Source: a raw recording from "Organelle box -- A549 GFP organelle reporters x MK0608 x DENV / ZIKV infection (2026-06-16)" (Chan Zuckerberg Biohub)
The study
Live A549 human lung adenocarcinoma cells carry one GFP organelle marker and one mCherry virus reporter. Wells combine infection or none with the antiviral MK-0608 (30 µM, blocks viral genome replication) or its solvent DMSO. For this marker there are uninfected and Zika wells, each with DMSO or drug.

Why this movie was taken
It is one of 16 fields of the Zika plus DMSO well, not chosen for what it shows; fields may overlap and are not independent replicates. Top left: GFP-G3BP1, a stress granule marker (maximum projection, perhaps not the full cell depth). Top right: label-free phase, one plane. Bottom left: mCherry pAL17, a ZIKV translocation sensor; from general knowledge, such sensors are anchored in the endoplasmic reticulum and move to the nucleus when cut by the viral protease. Bottom right: merge, GFP green, mCherry magenta. Four frames, at 0, 6, 12 and 18 h after the first; filming began a few hours after virus was added, dose not given. 0.353 µm per pixel. Contrast is fixed, gamma 0.7; bright parts can saturate. No bleaching, drift or focus correction. Cells can move, divide or detach unseen between frames.

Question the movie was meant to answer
Do the distributions of G3BP1 and of the virus sensor change over 18 h in Zika-exposed cells without antiviral, and if so when and in which cells?

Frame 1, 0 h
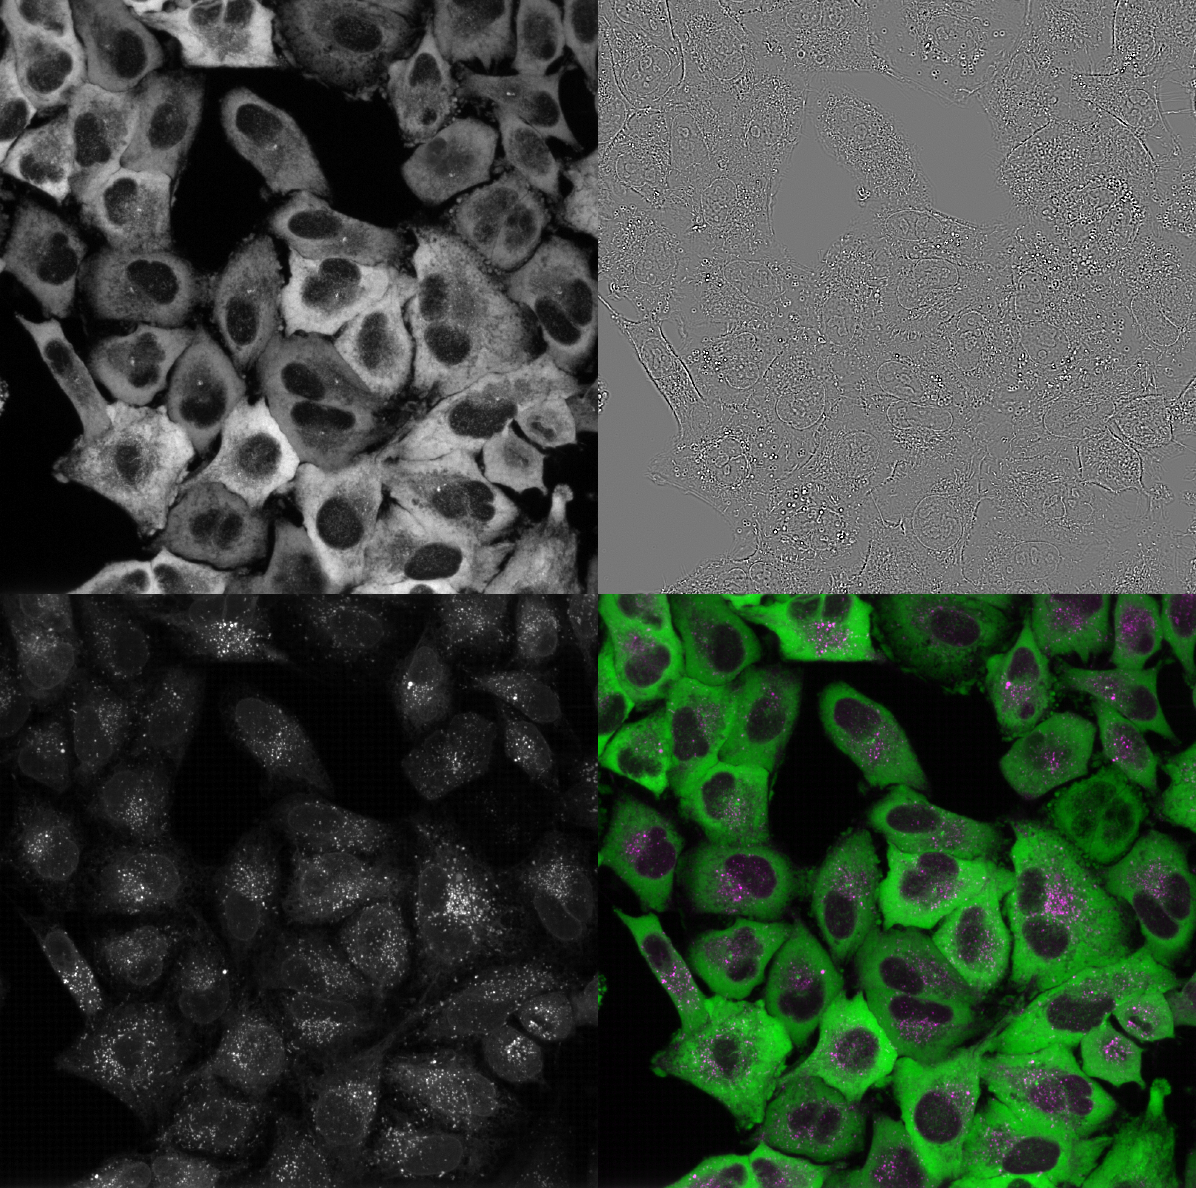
These A549 lung epithelial cells are a host for Zika virus, whose RNA genome is translated at the endoplasmic reticulum into one polyprotein that the viral NS2B-NS3 protease helps cut. The pAL17 sensor exploits that protease: intact, it should stay on the ER, and once cut, its mCherry part should enter the nucleus. G3BP1 reports the host side. It is a cytosolic RNA-binding protein that condenses with stalled mRNAs into stress granules when translation initiation is blocked; in other work, flaviviruses often suppress these granules. With only DMSO present, no drug restrains genome replication.

At this point the cells look unstressed and show no clear protease activity. G3BP1 is spread through the cytoplasm and largely excluded from nuclei, with only one or a few tiny spots in some cells, too sparse for a typical stress granule response; uninfected cells carry the same spots. Its level differs widely between neighbours, probably reflecting unequal reporter expression. The sensor has two pools. A faint reticular haze that continues as a thin rim around each nucleus is what intact, ER-anchored sensor should look like. The brighter perinuclear puncta are probably reporter held in lysosomes or clustered in ER. At least one cell has almost no sensor and could not report infection. Nuclei carry only a dim signal, about as bright as the haze around them, the baseline for later. The cells are flat and spread in an incomplete sheet, several with paired or lobed nuclei. Low sensor cleavage does not mean uninfected: a few hours after virus addition, protease may still be scarce.

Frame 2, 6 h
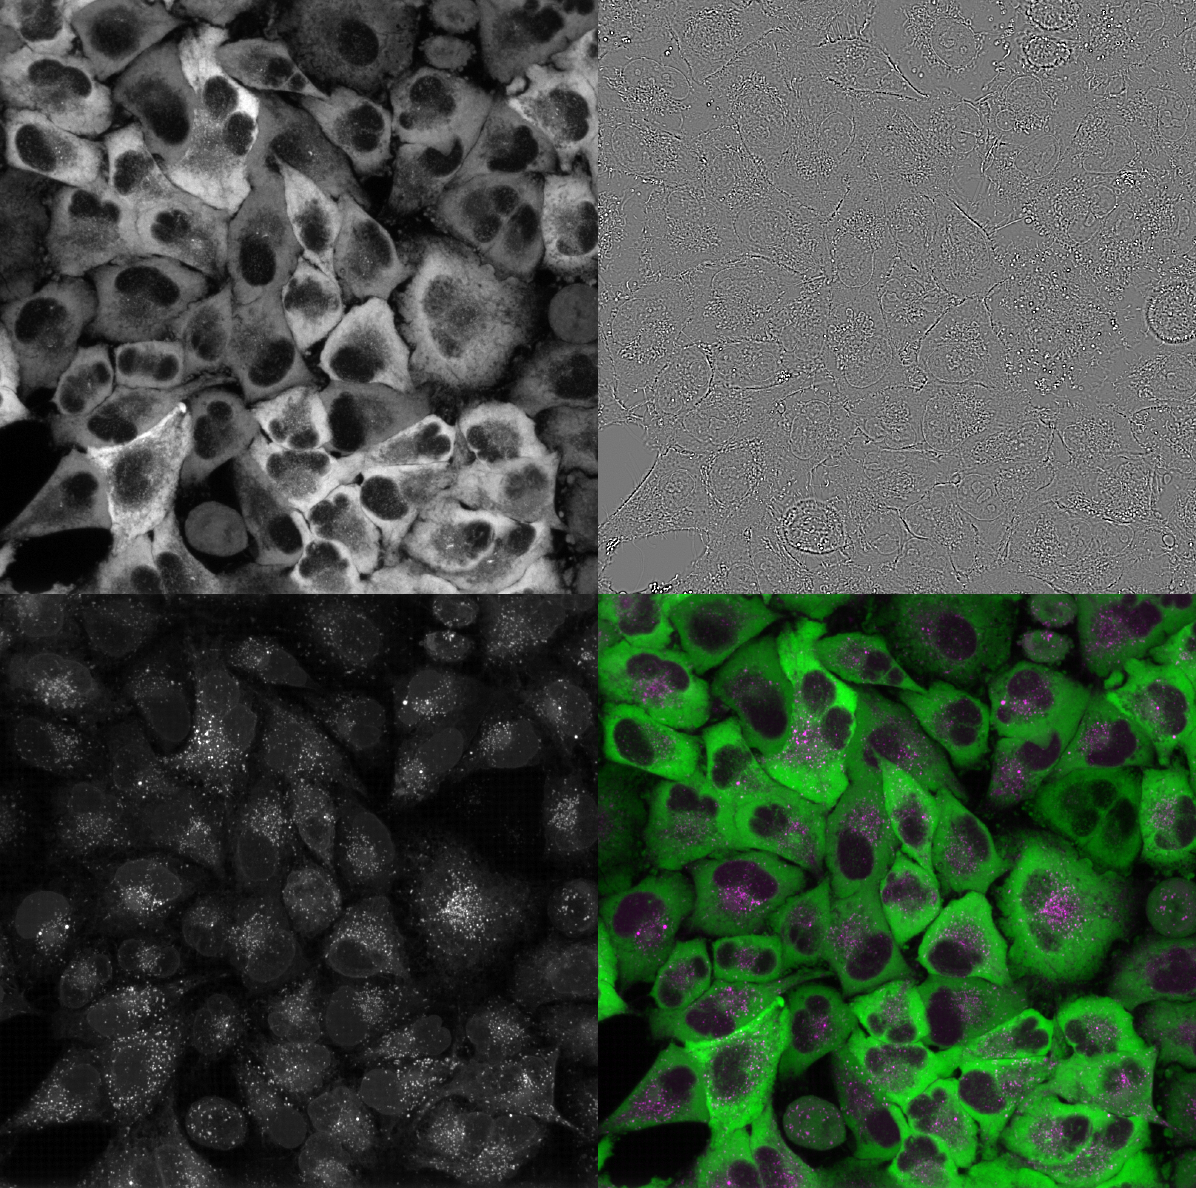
The cells are still growing and migrating rather than showing a widespread response to virus. They have spread into most of the large gap, and more, smaller cells now crowd the lower part of the sheet, which suggests division, though entry from outside the field could contribute. Several cells have rounded up, and in them G3BP1 fills the whole body with no sharp dark nucleus. This fits mitosis, when nuclear envelope breakdown lets cytosolic protein mix through the cell; sensor puncta in the roundest cells leave the middle clear, where condensed chromosomes would lie. Two small round cells side by side are probably new daughters, though early detachment cannot be excluded.

G3BP1 otherwise remains diffuse and excluded from nuclei, without widespread granules, so there is no sign of a strong translation block. The sensor is still mainly in perinuclear puncta, with the ER haze and nuclear rims intact. One cell stands out: its nucleus has filled evenly, to about 3.5 times the cytoplasm beside it, possibly the first cleavage in this field. A similar nucleus can be found in an uninfected well, so a single one does not establish it. Infection could still be at an early stage, with too little protease to register, or many cells may be uninfected.

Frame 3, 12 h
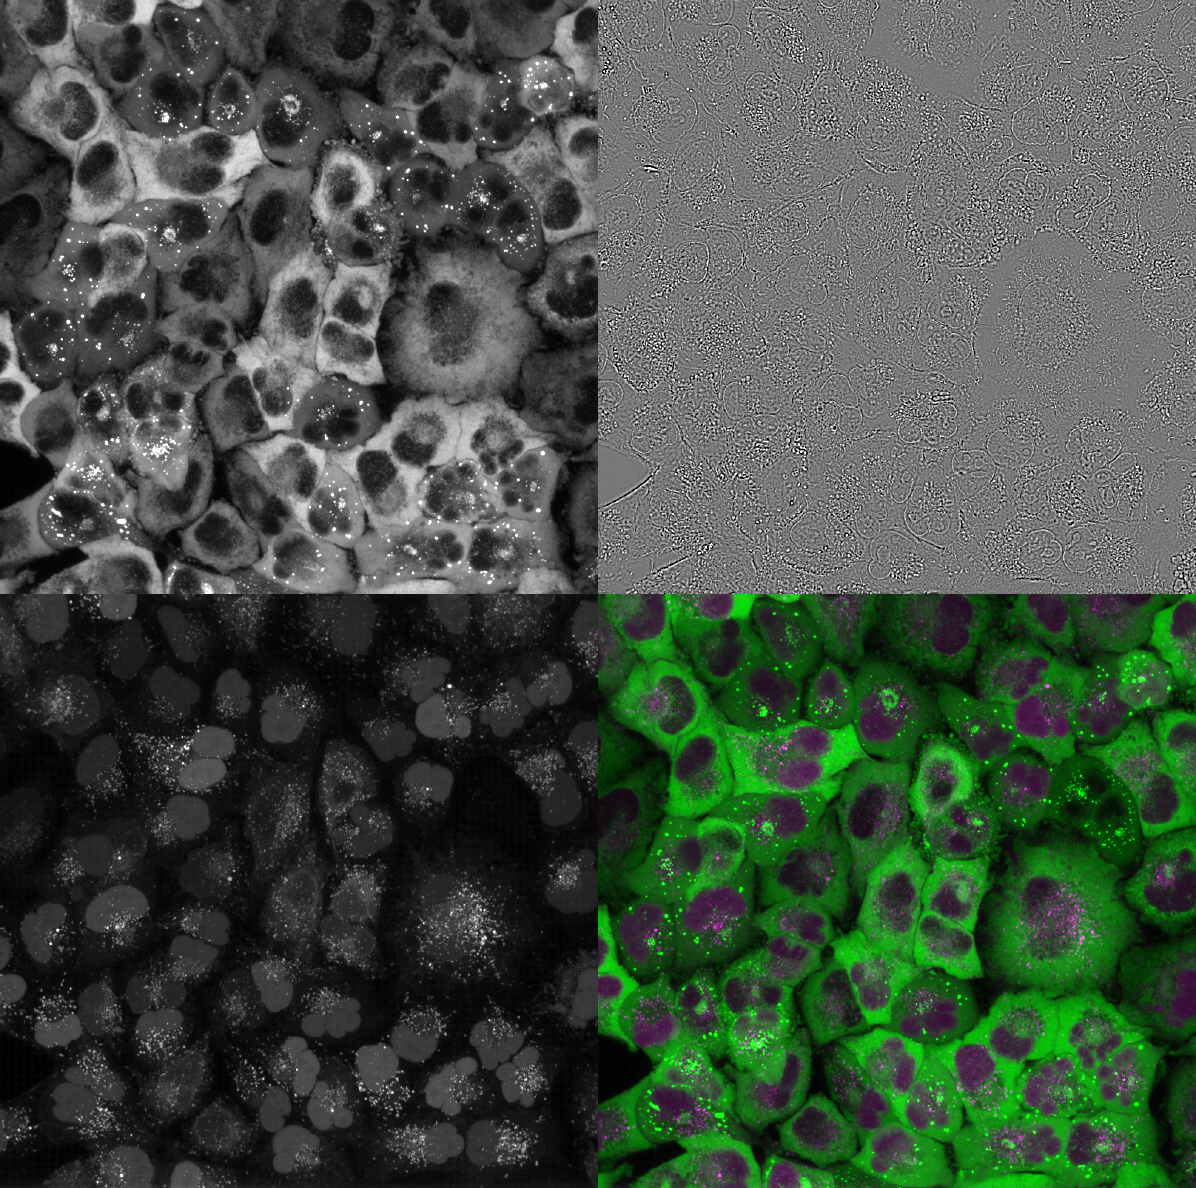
Viral protease is now active in much of the sheet, so Zika proteins are being made: many nuclei have filled evenly with sensor, as expected when mCherry is cut from the ER. The loss shows at the source too. In responding cells the ER haze and nuclear rim fade as the nucleus fills, so much of the ER-anchored pool has probably been cut, although thinning or clustering of the ER itself could contribute. The puncta remain, but uninfected cells hold them as well, so they may be lysosomal reporter beyond the protease's reach rather than proof of partial cleavage. Several nuclei are lobed around a juxtanuclear zone. Zika gathers ER there into replication compartments in other work [PMC10754076], but lobed nuclei are common in uninfected A549 cells here, so shape alone is not evidence.

Many cells also assemble G3BP1 granules, scattered through the cytoplasm and clustered or ringed beside the nucleus. Some of these cells have dim diffuse G3BP1, others stay bright. Probably double-stranded viral RNA drives this. In Zika-infected A549 cells PKR phosphorylates eIF2α [PMC10653888], which could stall initiation. In A549 cells double-stranded RNA can also activate RNase L, which makes smaller, rounder G3BP1 bodies that are not stress granules [PMC10830107]; G3BP1 alone cannot separate the two. The juxtanuclear clusters could instead be G3BP1 at replication sites.

The two responses are not locked together. Some cells with sensor-filled nuclei keep diffuse G3BP1, perhaps through viral suppression or earlier timing, and an adjoining granule-rich pair has almost no sensor to report cleavage. The large flat cell shows neither response clearly. Six-hour sampling cannot order the two events.

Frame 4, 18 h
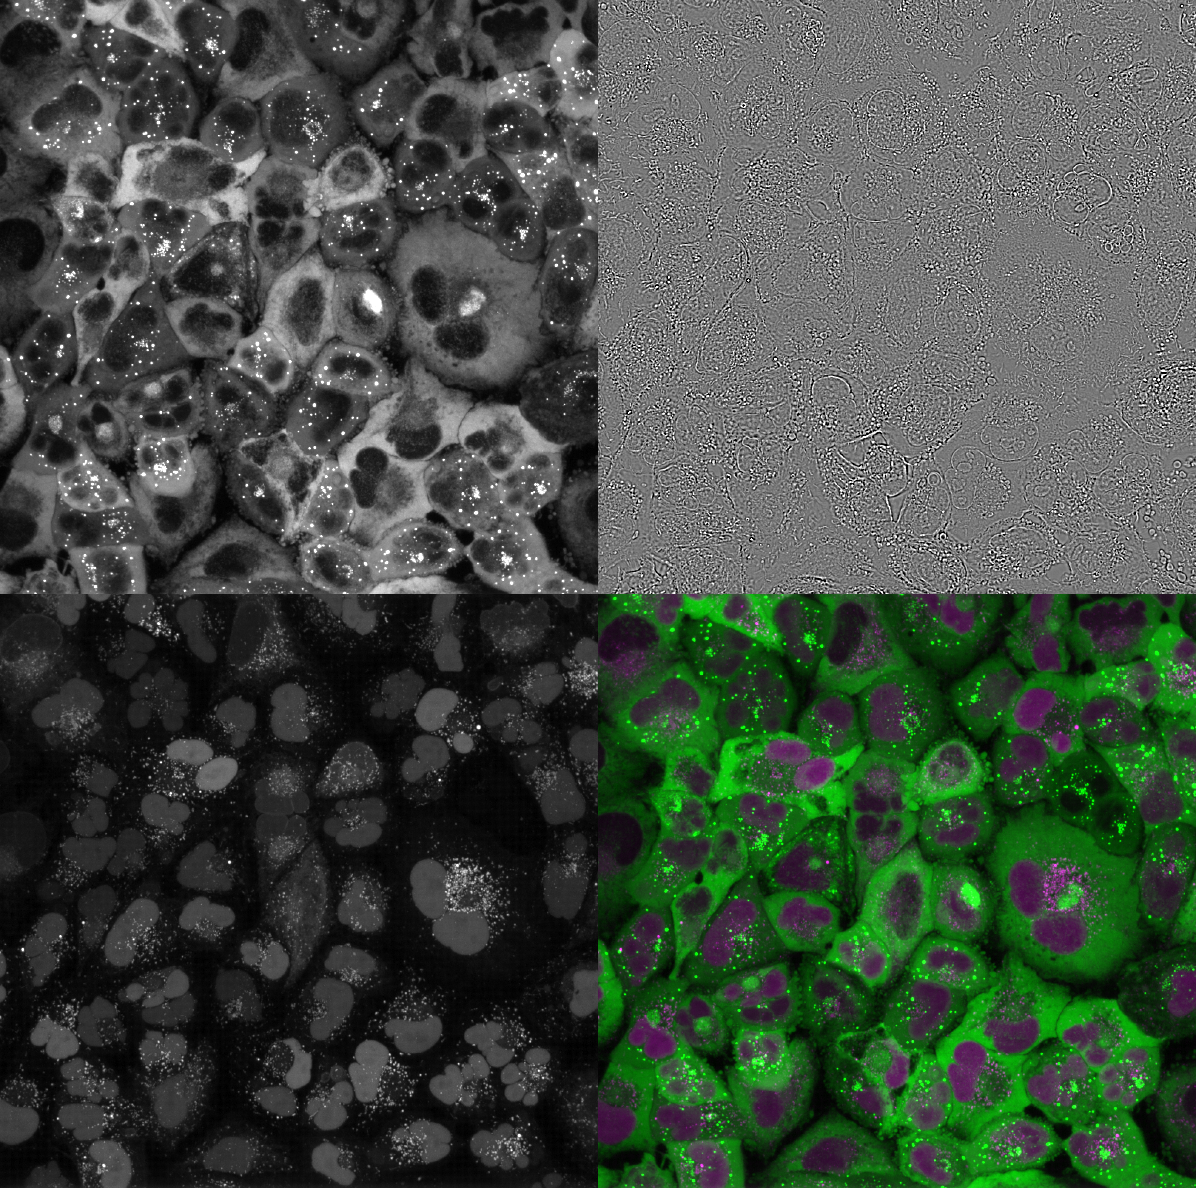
Viral protease activity has now reached most of the sheet, and more cells carry G3BP1 granules. The ER pool of sensor has faded further, while diffuse G3BP1 across the sheet is about 15% below its 6 h level, which could reflect condensation, lower synthesis or loss. The large flat cell, which showed neither response clearly at 12 h, now has two sensor-filled nuclei beside a compact G3BP1 mass. It was already binucleate at the start, so its two nuclei are not a product of this interval. The mass sits in a pocket within its perinuclear cluster of sensor puncta.

A smaller neighbour holds an even denser juxtanuclear mass. Its remaining cytoplasm is only slightly dimmer than average, so the mass is not clear evidence that the diffuse pool was drained. These masses differ from the scattered granules. They are probably G3BP1 gathered at the replication compartment, though aggregated protein is possible.

The responses remain uncoupled: a bright cell with two strongly sensor-filled nuclei still has diffuse G3BP1, while the sensor-poor pair still has granules. A spindle-shaped cell keeps the sensor cytoplasmic and G3BP1 diffuse, so it may be uninfected or lagging. Some cells are blebbed or shrunken, perhaps early cytopathic damage, but death is not shown and blebbing was present earlier.

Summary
Zika RNA is translated at the ER, where the viral protease cuts the polyprotein. The same protease should release the sensor's mCherry into the nucleus. G3BP1 reports the host side, condensing with stalled mRNAs when translation initiation is blocked.

At 0 and 6 h, the cells spread, rounded up as if for mitosis and crowded together, while G3BP1 stayed diffuse and the sensor lay in ER haze, nuclear rims and perinuclear puncta. By 12 h, sensor filled many nuclei as the ER haze faded, indicating protease activity and hence infection, and many cells carried scattered or juxtanuclear G3BP1 granules. By 18 h, both responses had spread, and a few cells, including the large binucleate one, had gathered G3BP1 into compact masses beside the nucleus. Puncta persisted throughout, as in uninfected cells, so they need not be uncut sensor. Some infected-looking cells kept diffuse G3BP1, so viral protein production did not oblige every cell to form granules. Viral RNA sensing by PKR, RNase L or both probably drives the granules, but nothing here tests that.

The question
Yes, both distributions change, mainly between 6 and 12 h and further by 18 h. By automatic outlines, which include some gaps between cells, sensor-filled nuclei number 0 of 58, 1 of 76, 34 of 79 and 44 of 85 at the four times. G3BP1 spots stay near 200 at 0 and 6 h, the level of uninfected cells, then reach about 560 and 790. By 18 h most cells have sensor-filled nuclei, and many of these have granules. Exceptions run both ways: a bright cell with two sensor-filled nuclei keeps diffuse G3BP1 at 12 and 18 h, and a sensor-poor pair has granules at both times. The large flat cell clearly responds only between 12 and 18 h.

Comparison wells support infection as the cause. A second field of this well changes alike. One field from each of two uninfected wells, with DMSO or MK-0608, shows no rise in granules and almost no filled nuclei through 18 h. In two fields of the Zika plus MK-0608 well, filled nuclei are rare at 12 h and reach 25 of 81 and 12 of 64 at 18 h, with few granules. The drug therefore appears to delay the response rather than abolish it, and sensor release probably tends to precede granules. This is one well per condition, and six-hour gaps still hide the order within a cell and blur cell identity.

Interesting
1. Compact G3BP1 masses beside nuclei at 18 h, and a ring-like cluster at 12 h, differ from scattered granules. They could be G3BP1 at replication sites, or aggregates. The structures are clear; their identity is uncertain. Test by staining for double-stranded RNA, NS3 and eIF3, and with cycloheximide, which should dissolve classical stress granules; RNase L-deficient cells would separate stress granules from RNase L bodies.

2. Median cytoplasmic G3BP1 falls about 15% from 6 to 18 h here and about 22% in a second field of the well, but not in uninfected cells. Condensation may deplete the diffuse pool, or infection may lower G3BP1. Dim cells do not clearly form granules more often than bright ones. I am moderately sure of the fall, not its cause. Track cells every 15 minutes, measuring total G3BP1 and phosphorylated eIF2α, with and without PKR.

3. When MK-0608 is present, many nuclei have filled with sensor by 18 h while granules remain scarce. Granules may need more viral RNA than sensor cleavage does, or simply more time. I am moderately sure of the pattern, from two fields of one well. Film drug-treated cells for longer while measuring double-stranded RNA in each cell. Lobed nuclei, by contrast, are also common in uninfected cells and are a poor sign of infection.

